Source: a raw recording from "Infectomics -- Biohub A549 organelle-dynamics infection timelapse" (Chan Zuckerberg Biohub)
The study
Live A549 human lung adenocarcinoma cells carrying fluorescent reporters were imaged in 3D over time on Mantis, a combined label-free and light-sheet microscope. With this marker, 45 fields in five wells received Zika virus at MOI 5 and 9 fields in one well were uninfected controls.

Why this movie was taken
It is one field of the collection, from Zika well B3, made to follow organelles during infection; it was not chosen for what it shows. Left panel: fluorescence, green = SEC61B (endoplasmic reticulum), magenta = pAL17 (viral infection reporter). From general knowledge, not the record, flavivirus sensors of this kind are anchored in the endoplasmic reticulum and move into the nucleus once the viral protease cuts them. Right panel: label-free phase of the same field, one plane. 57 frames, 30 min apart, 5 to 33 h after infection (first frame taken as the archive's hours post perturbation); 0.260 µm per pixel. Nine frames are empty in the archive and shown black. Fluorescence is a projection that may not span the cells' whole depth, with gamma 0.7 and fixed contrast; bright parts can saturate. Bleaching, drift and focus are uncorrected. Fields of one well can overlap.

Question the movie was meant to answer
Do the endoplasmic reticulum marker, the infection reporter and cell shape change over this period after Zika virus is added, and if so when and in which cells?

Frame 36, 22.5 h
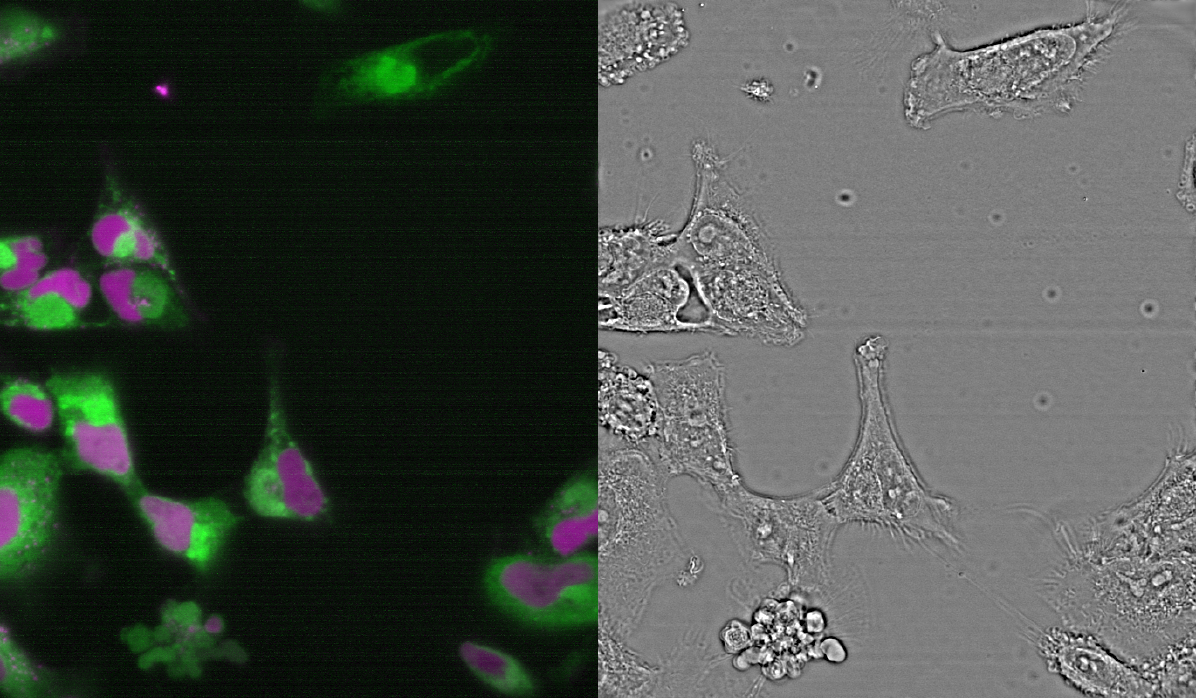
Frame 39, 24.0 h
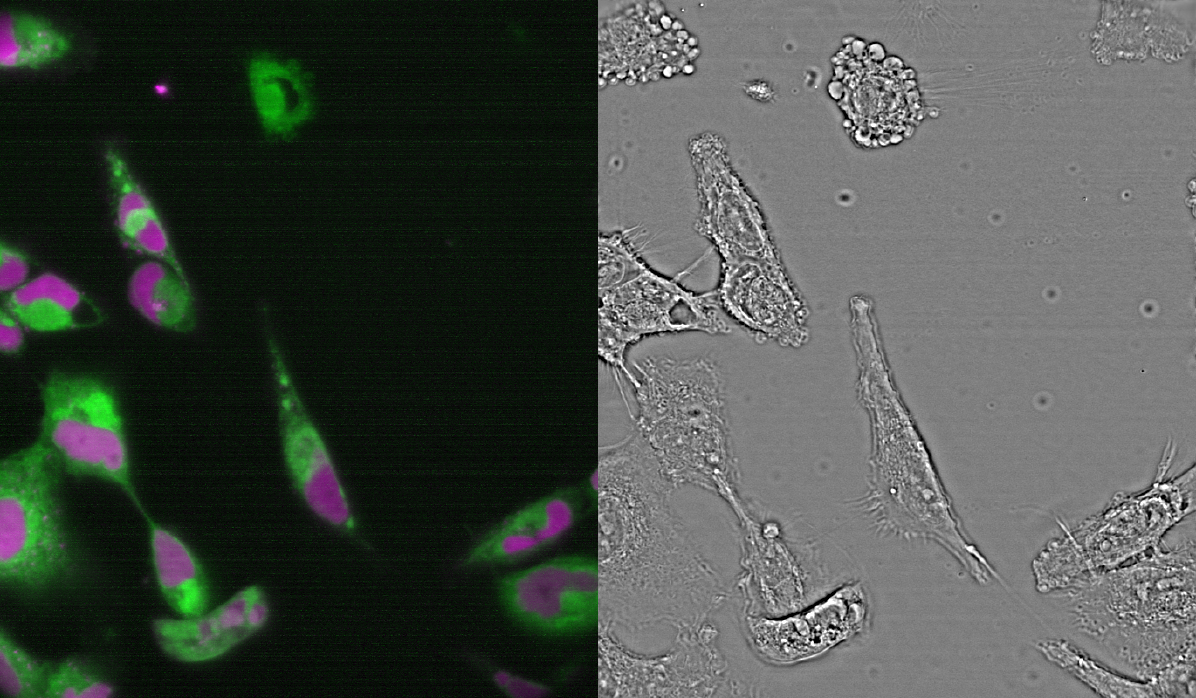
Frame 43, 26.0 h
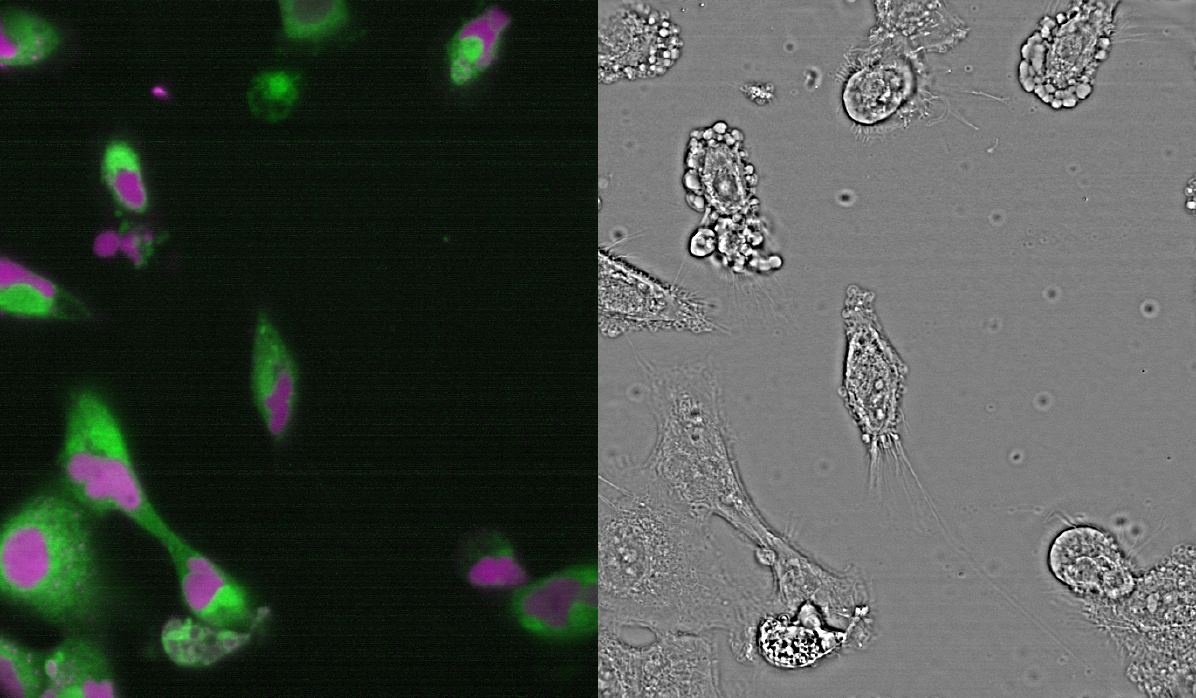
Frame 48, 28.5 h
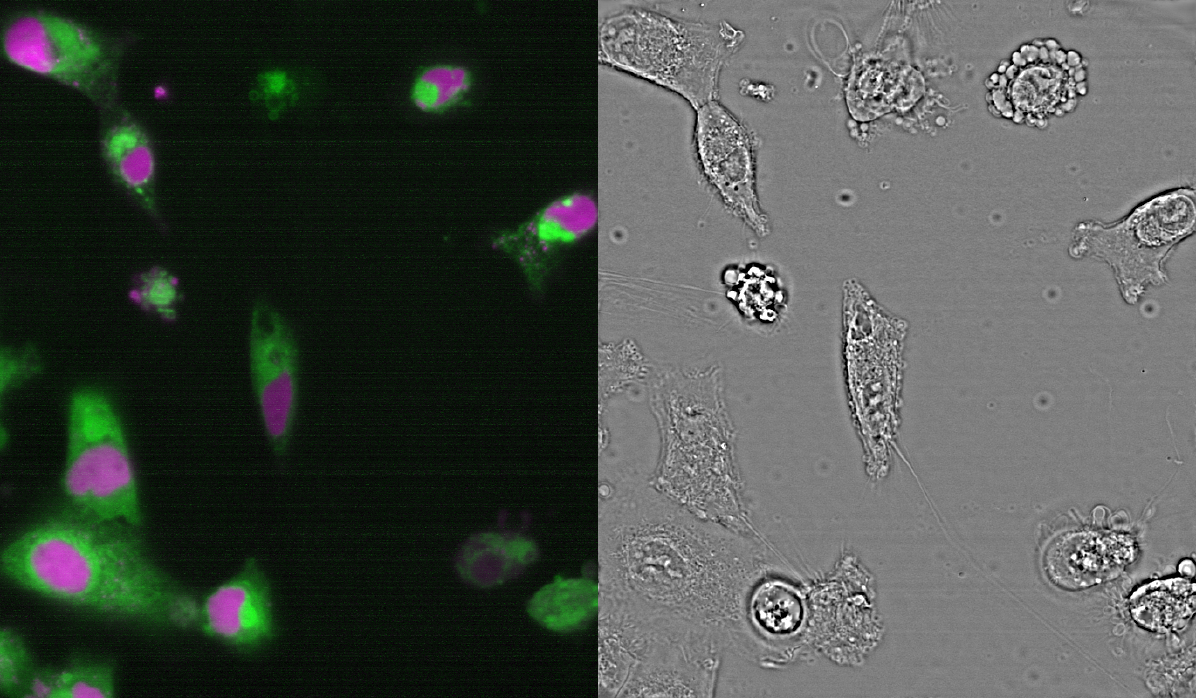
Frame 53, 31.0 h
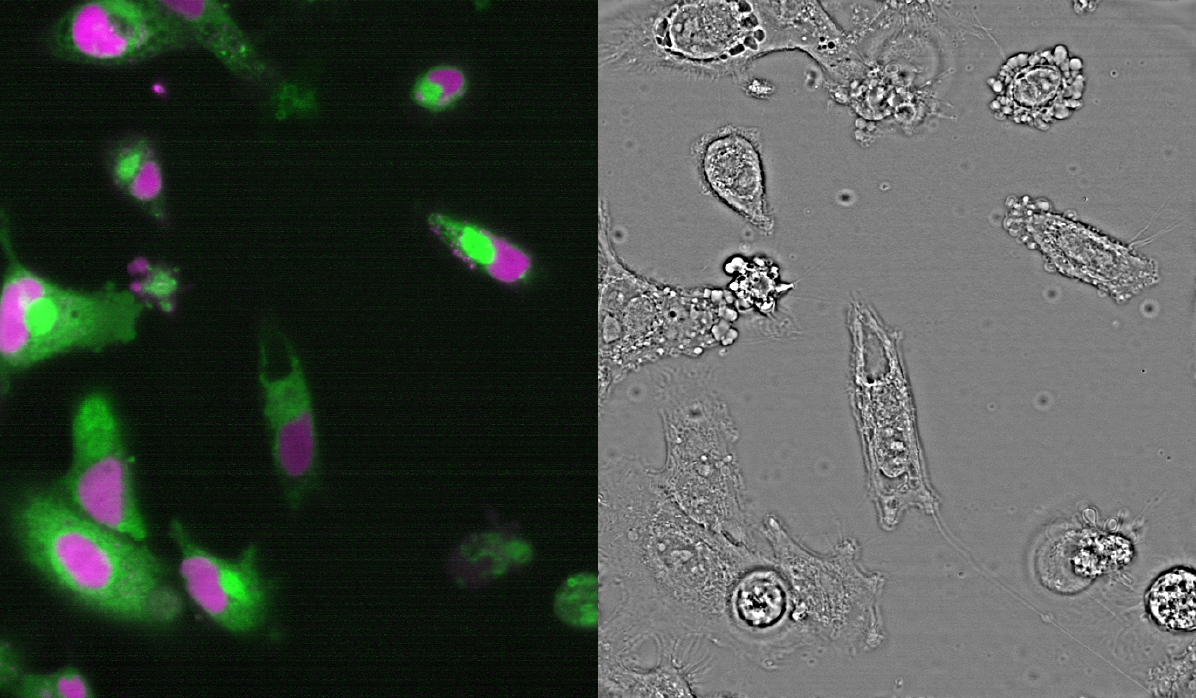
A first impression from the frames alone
Two sisters condense their ER together, then diverge: one mass loosens while the other compacts and its nucleus gains pAL17. Seen: both sisters carry dense, irregular SEC61B patches beside their nuclei from about 21-25 h. From 26.5 h the upper sister's patch becomes a soft round area. By 30.5-33 h it is hard to tell from the surrounding cytoplasm, while its lobed nucleus smooths and its pAL17 stays about level. The lower sister's patches become one compact mass that indents the nucleus, and its nuclear pAL17 rises. Inference: condensation may be reversible or may stall, although both cells inherited similar cytoplasm. Uneven inheritance of viral RNA, tension, or the lower sister's contact with the granular cell's corpse could separate them. The notes treat the masses as persistent in both cells, so a possible reversal needs testing. Flattening or defocus could also soften the upper mass.

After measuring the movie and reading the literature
Bright ER clump fades in one sister
Two cells born from one Zika-exposed cell both packed endoplasmic reticulum into a bright clump beside the nucleus; over about ten hours one clump faded in the projected image while the other brightened, but whether the first truly came apart could not be tested.

The decisive tests for reversal, a z-stack of the mass and a stain for viral RNA or NS3, could not be run. What follows is one sister pair in a projection.

A cell in the lower cluster of a Zika-treated field divides between 19 and 20.5 h. It already held bright ER beside its nucleus, and dense SEC61B patches are back in both daughters within about an hour. The daughters then part ways.

In the upper daughter the mass fades from about 23.5 h, earlier than first noted. Its brightest signal falls from 240 to about 130, and its area above a fixed threshold from 116 to 15 µm2, with small reversals on the way. In the lower daughter the patches merge, dim slightly, then brighten to the display ceiling and indent the nucleus. Its mean nuclear reporter rises from 93-104 to 174 while the upper stays near 120. Part of that is concentration: the lower nucleus shrank, and its integrated reporter is up only 19% from frame 36, though 69% from its low point.

Nuclear edge sharpness is unchanged, and a neighbour and the lower sister brighten late, so defocus and bleaching are unlikely. Saturation would understate the change. The projection could still have produced part of it: the mass may have moved out of the imaged depth, and the upper cell's footprint changes.

The masses resemble the perinuclear ER that flaviviruses are known to concentrate. They occur in all four other Zika movies and were not seen by eye in one control. Dimming of single masses was measured in three more cells, two in A4 and one in B2, and seen by eye in one A3 cell. But two of those three keep an outline and the third re-brightens, so the upper sister is the only one of four measured cells whose mass blends into the cytoplasm. This lowers the case for reversal. The automated survey could not tell control from infected cells and gives no frequency.

Cytoplasm elsewhere in the upper cell brightens, as redistribution predicts, but total SEC61B falls by a third, as marker loss predicts. I put marker loss first. Smoothing of the upper nucleus is not evidence, since its lobes faced away from the mass. A neighbour's reporter rises without a compact mass. Why the sisters differ is untested.

There is no source paper. The nearest work I opened filmed Zika ER clusters merging and inferred an irreversible trend (PMC10754076). What is left as new is a fading mass beside a sister's growing one, an exception worth testing rather than a refutation.

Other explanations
1. Marker loss or dilution, about 45%. For: total falls 34%; masses in A4 and B2 dim but keep outlines. Against: U's other cytoplasm does not dim.
2. Projection or shape: mass partly leaves the projected depth, or the cell changes thickness, about 25%. For: no z-stack; U's footprint changes by up to 27%; an A4 mass re-brightens as its cell reshapes. Against: gradual 10 h course, stable nuclear-edge sharpness, flat in phase. Edge sharpness tests nuclear focus, not whether the mass is inside the range.
3. Defocus, about 2%: edge sharpness unchanged. Bleaching or lamp drift, about 2%: N and L brighten late. Saturation, about 1%: it would hide both trends.
Why the sisters differ is untested (one pair). Bridge or tension: the bridge lasts to about f47 but fading starts at f38-39, so its breaking is not the trigger; tension itself is open. Corpse: L touches it from about f38-39 and brightens after f45; possible. Viral load: U had slightly more pAL17 at f33 (106 against 84), so this reporter level did not predict direction in this pair. Dying: L's edge blebs at f57. N has no compact mass, yet its nuclear pAL17 rose 126 to 202, so mass and reporter rise are not obligately linked.

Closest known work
Nearest: PMC10754076 (opened, selected passages). Live SIM of Zika ER clusters in HeLa cells growing, merging and converging into perinuclear main replication compartments. Same: several patches merging beside the nucleus (as in L). Different: division of clusters was hardly observed, 'implying the irreversible trend of ER centralization'; passages read show no fading and no sisters. Left as new: one sister's mass fading in projection while the other's grows. It does not refute irreversibility, because disassembly is untested.
PMC13288479 (opened, passages): Zika and West Nile replication vesicles cluster on one side of the nucleus in A549, aggresome-like; late microtubule drugs did not disperse West Nile clusters; no spontaneous dispersal in passages read.
PMC7708840 (opened, passages): Zika-induced dense central tubular ER matrix; no reversal in passages read.
PMC9640912 (opened, passages): nuclear reporter plus ER marker in live dengue-infected U2OS; linear nuclear rise, whereas U plateaus.
PMC11915877, PMC5850402, PMC8435300: listings only, not opened.

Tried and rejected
- First cell masks included the corpse or N; whole-cell values from it are not used. U was redone with a distal region and a watershed.
- Automated mass/cytoplasm survey: 21 of 60 tracks (12 frames or longer) in five Zika movies fell, 0 of 4 in the control. The control's median maximum ratio (4.41) is as high as infected cells', so the metric does not identify masses and gives no prevalence or absence. Of the 21, only U and three in A4 and B2 were viewed closely; 17 were not checked one by one.
- A persistent bright B2 mass chosen as positive comparison was lost by the tracker; L served as the positive.
- Counter-results: one A4 mass re-brightened 92 to 124; the B2 and second A4 masses keep outlines; L dimmed slightly before brightening; L's integrated nuclear pAL17 is only +19% from f36; U's mass/cytoplasm ratio is not monotonic (3.8 at f42, 5.1 at f45, 2.6 at f57).
- My first statement that L's nuclear shrinkage does not contribute to its pAL17 rise was too strong and is withdrawn.
- Search for sister divergence in RNA virus infection found nothing relevant.

